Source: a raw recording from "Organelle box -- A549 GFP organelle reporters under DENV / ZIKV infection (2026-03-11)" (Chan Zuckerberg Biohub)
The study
Live A549 human lung adenocarcinoma cells, each well carrying one GFP-tagged organelle marker, were imaged in 3D every 6 h on a spinning-disk confocal under four conditions: two uninfected replicate wells, Dengue virus and Zika virus.

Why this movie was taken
It is one of 17 uninfected control fields for the RPL36 marker (wells A4 and B4; this one is B4), for comparison with Dengue (well C4) and Zika (well D4) fields shown with the same layout and fixed contrast. No virus was added to this well. Left panel: GFP-tagged RPL36, a marker for ribosomes, as the archive's maximum projection, which may not span the cells' whole depth; gamma 0.7, and the brightest parts can saturate. Right panel: label-free phase of the same field, one plane. Scale 0.353 µm per pixel. Only 4 frames, at 0, 6, 12 and 18 h after the first frame; filming began a few hours after virus was added to the infected wells. Cells can move, divide or detach unseen between frames. Bleaching, drift and focus are not corrected. Fields of one well may overlap and are not independent replicates. The field was not chosen for what it shows and may be uneventful.

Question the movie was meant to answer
Without virus, what do the distribution and brightness of GFP-RPL36 and the number, shape and arrangement of the cells look like over 18 h, as a baseline for the infected wells?

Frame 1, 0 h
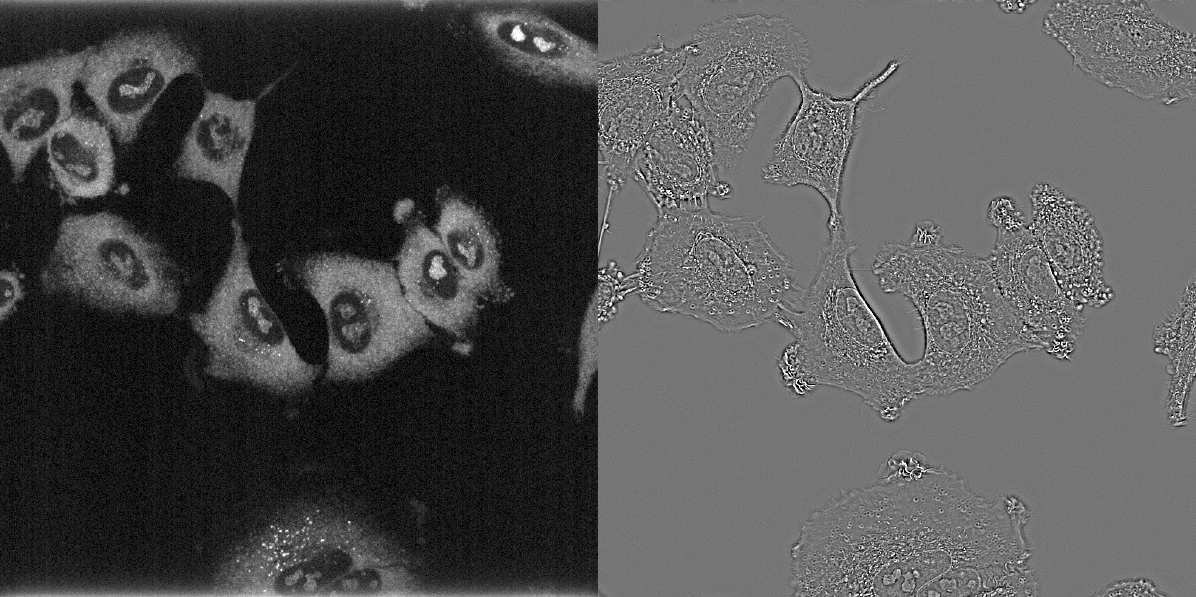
These A549 lung carcinoma cells are making ribosomes and keeping most of them in the cytoplasm. RPL36 (eL36) is a protein of the large ribosomal subunit. From other work, it is made in the cytoplasm, imported into the nucleus and built onto rRNA in the nucleolus, and the pre-60S particles then leave through nuclear pores to mature and translate. The tag shows each end of that route here: RPL36 fills the cytoplasm, is sparse in the nucleoplasm, and concentrates in one or more irregular nucleoli per nucleus. The signal cannot separate free protein from assembled subunits, or idle from translating ribosomes.

The balance varies between cells. One cell at the field's edge has nucleoli far brighter than its cytoplasm, while the cell joined to its neighbour by a thin tether has faint, ragged ones. Bright puncta beside some nuclei may be lysosomes holding tagged protein or autofluorescent material. They are most numerous in a very spread region with two pressed-together nuclei at the lower edge; a thin dark seam runs between these nuclei and on through the cytoplasm, so they are probably two touching cells rather than one multinucleate cell.

The cells are sparse, with about 13 nuclei in view, spread and mostly attached in small groups, with blebby protrusions at several margins and none clearly in mitosis. Dengue and Zika depend on host ribosomes, largely at the ER, so this uninfected field tests how much RPL36 and cell arrangement vary without virus.

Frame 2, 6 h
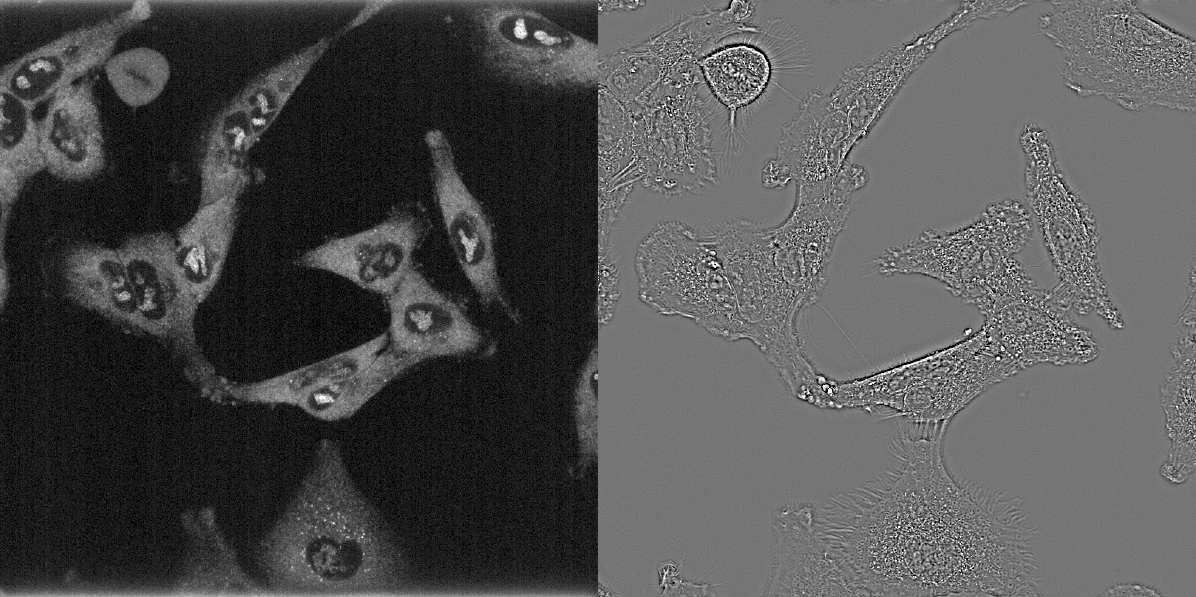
One cell has entered mitosis. Beside the upper-left group it has rounded up, still held by fine retraction fibres, and RPL36 fills it evenly except for a dark central bar. This is probably a metaphase plate seen edge-on, because condensed chromosomes exclude ribosomes. Its nucleoli are gone, as expected: in other work, CDK1 with cyclin B shuts down rRNA transcription and nucleoli disassemble [PMC4449194], while existing ribosomes stay in the cytoplasm.

The other cells have crawled and reshaped, turning compact groups into chains of elongated cells around a wider gap, with one spindle-shaped cell now separate. At the bottom, a cell bristles with retraction fibres where its edge pulled back, while it reaches toward the chain. Nuclei rise from about 13 to about 17, counting the mitotic cell, and several lie in close pairs. The pair at the left end of the chain sits where one nucleus lay before, and a thin dark seam separates the two. They are therefore more likely daughters of a division in this interval than a binucleate cell, although a neighbour moving alongside is possible.

RPL36 still fills interphase cytoplasm. Several nucleoli stand out more strongly, others remain faint, so nucleolar contrast varies widely without virus.

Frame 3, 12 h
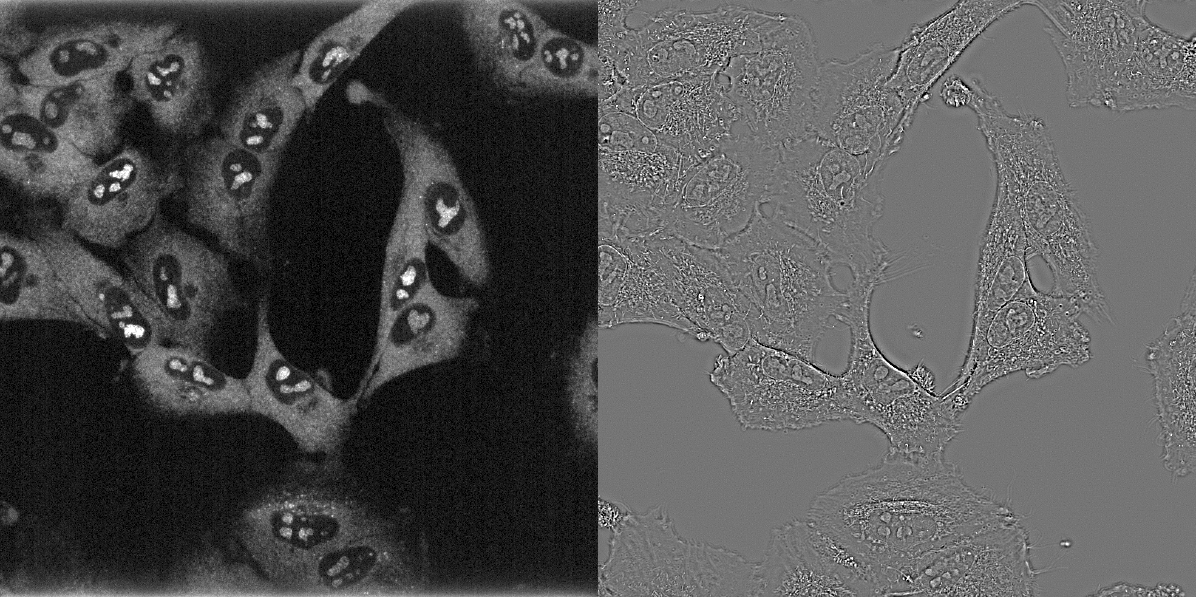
The cells have spread and joined into a larger, flatter sheet on the left, closing much of the gap between the two groups there. The formerly separate spindle-shaped cell now lies against its neighbours, so chains of cells enclose a tall open space. About 21 nuclei are visible, up from about 17, probably through division plus cells crawling in.

One likely division is in the upper-right cell, which held a single nucleus with two large, very bright nucleoli in both earlier frames. Two nuclei now lie in its place, each with several smaller, dimmer nucleoli, as expected when daughters rebuild them; in HeLa cells, nuclei start with many small nucleoli after mitosis that later fuse [PMC6879204]. A cell arriving over the edge cannot be excluded. The rounded mitotic cell is also gone and no cell is clearly in mitosis. It most likely divided and its daughters flattened into the sheet, as every nearby nucleus has nucleoli again, but I cannot identify the daughters.

RPL36 now concentrates more strongly in many nucleoli, as compact, bright bodies, while cytoplasmic signal is slightly lower than before, probably because flatter cells are thinner or from bleaching. Faster pre-60S assembly, slower release of particles, or a better-placed focal plane could each explain the nucleolar rise. A few upper-left nuclei still have faint nucleoli. Uninfected cells can therefore gain nucleolar contrast over hours, a caution when reading the infected wells.

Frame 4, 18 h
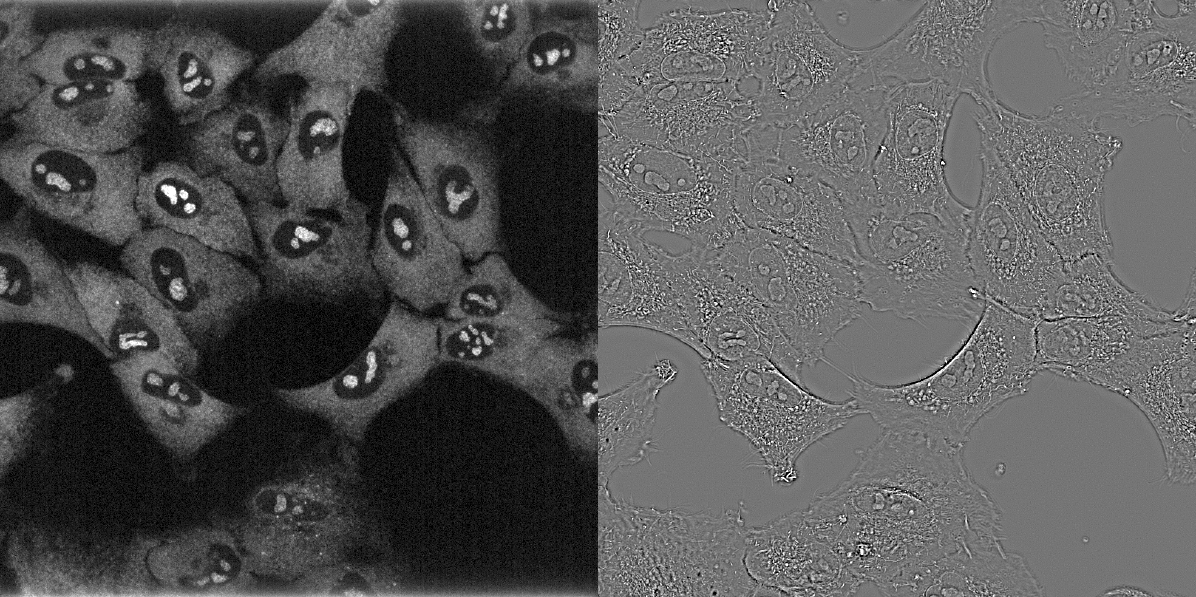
The cells have crawled together and closed most of the tall gap. Cells from the left sheet now meet the right-hand group, leaving a narrow slit above and a rounded opening below. Thin dark seams outline neighbours that touch but keep separate cytoplasms. About 25 nuclei are visible, up from about 21, again probably through division and cells entering the field. No cell is clearly in mitosis.

In the right-hand group, the cell with a Y-shaped nucleolus probably persists from 12 h, so a nucleolus can keep its form for hours while cells rearrange. Just below lie two close nuclei, one with many small nucleoli and one with a single long nucleolus and a few specks. A cell border runs between them, so this is not a binucleate cell. They may be recent daughters, since small nucleoli are typical soon after mitosis, but their unlike nucleoli leave an arriving neighbour possible. The upper-right pair has moved apart into two bordered cells with brighter nucleoli, which fits daughters maturing.

RPL36 still fills cytoplasm and nucleoli. Nucleoli now change in opposite directions: of 15 nuclei matched to 12 h by position, about half brightened, including the faint upper-left ones, and half dimmed. The Y-shaped nucleolus dimmed by about a fifth, but so did its cytoplasm, leaving their ratio unchanged, so bleaching, focus or a thinner cell explains it as well as reduced assembly. The uninfected baseline is a filling sheet whose nucleolar contrast varies cell by cell.

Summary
RPL36 is a large-subunit ribosomal protein. From other work, it joins pre-60S particles in the nucleolus, and these mature in the cytoplasm. The tag fits that route throughout: RPL36 fills the cytoplasm, is sparse in the nucleoplasm and concentrates in nucleoli. It reports where the protein is, not how fast ribosomes are made or used.

At 0 h the cells formed small, blebby groups with nucleoli of very unequal brightness. By 6 h they had stretched into chains, and one had rounded up in probable metaphase, with RPL36 spread through it except for a dark bar where chromosomes probably lay. By 12 h that cell had gone, probably divided, the upper-right cell had been replaced by a pair of likely daughters, the left group had become a flat sheet, and many nucleoli were bright and compact. By 18 h the sheet had met the right-hand group, while some nucleoli brightened further and others dimmed. Visible nuclei rose from about 13 to 17, 21 and then 25, through an unknown mix of division and migration.

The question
This movie answers the question partly. All four frames show the baseline distribution: cytoplasm filled, nucleoli marked and nucleoplasm dark. Cytoplasmic signal fell by roughly a fifth over 18 h, and by about 9 to 25% in three other uninfected fields, probably from thinner, spreading cells or bleaching, so a modest fall in an infected well is not by itself a viral effect. Nucleolar brightness varies between cells; the typical nucleolus rose from about 1.7 times its surrounding cytoplasm at 0 h to about 3 times at 12 and 18 h, although individual nuclei moved both ways. Cell arrangement changes most, from sparse groups (0 h) through chains (6 h) to a largely joined sheet with gaps (18 h), with cells covering about 44% of the field at first and 75% at the end. Cells look healthy, with one clear mitosis, other probable divisions and no obvious death. The six-hour gaps make most cell tracking uncertain, focus and bleaching limit intensity claims, and one field cannot give the spread between wells. It contains no infected cells, so it cannot show an infection effect.

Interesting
First, nucleoli change form around likely divisions: the upper-right nucleus with two very bright nucleoli (0 and 6 h) gives way to two nuclei with several smaller, dimmer ones (12 h), which are brighter at 18 h, while the Y-shaped nucleolus probably persisted from 12 h. This fits many small nucleoli re-forming after mitosis and later fusing, as in HeLa cells [PMC6879204]. Confidence is moderate, because the division itself was not seen. Imaging every 10 minutes with a cell-cycle reporter outside the GFP channel would test this, and EU labelling would show whether nucleolar brightness follows rRNA synthesis.

Second, RPL36 puncta are concentrated in large cells at the bottom, clearest at 0 and 6 h and fewer later. They could be ribosomes or tagged protein in lysosomes, or autofluorescence. The puncta are clear, but their identity is a guess. LysoTracker, untagged cells and bafilomycin would separate these, although GFP dims in acid.

Third, blebby margins are common at 0 h and scarcer by 18 h as cells flatten and touch. The cells may be recovering from plating or handling, or contact may be quieting their edges. I am moderately sure of the trend, not the cause. Varying seeding density and time before imaging would test it, and matters because blebbing could be mistaken for infection damage.

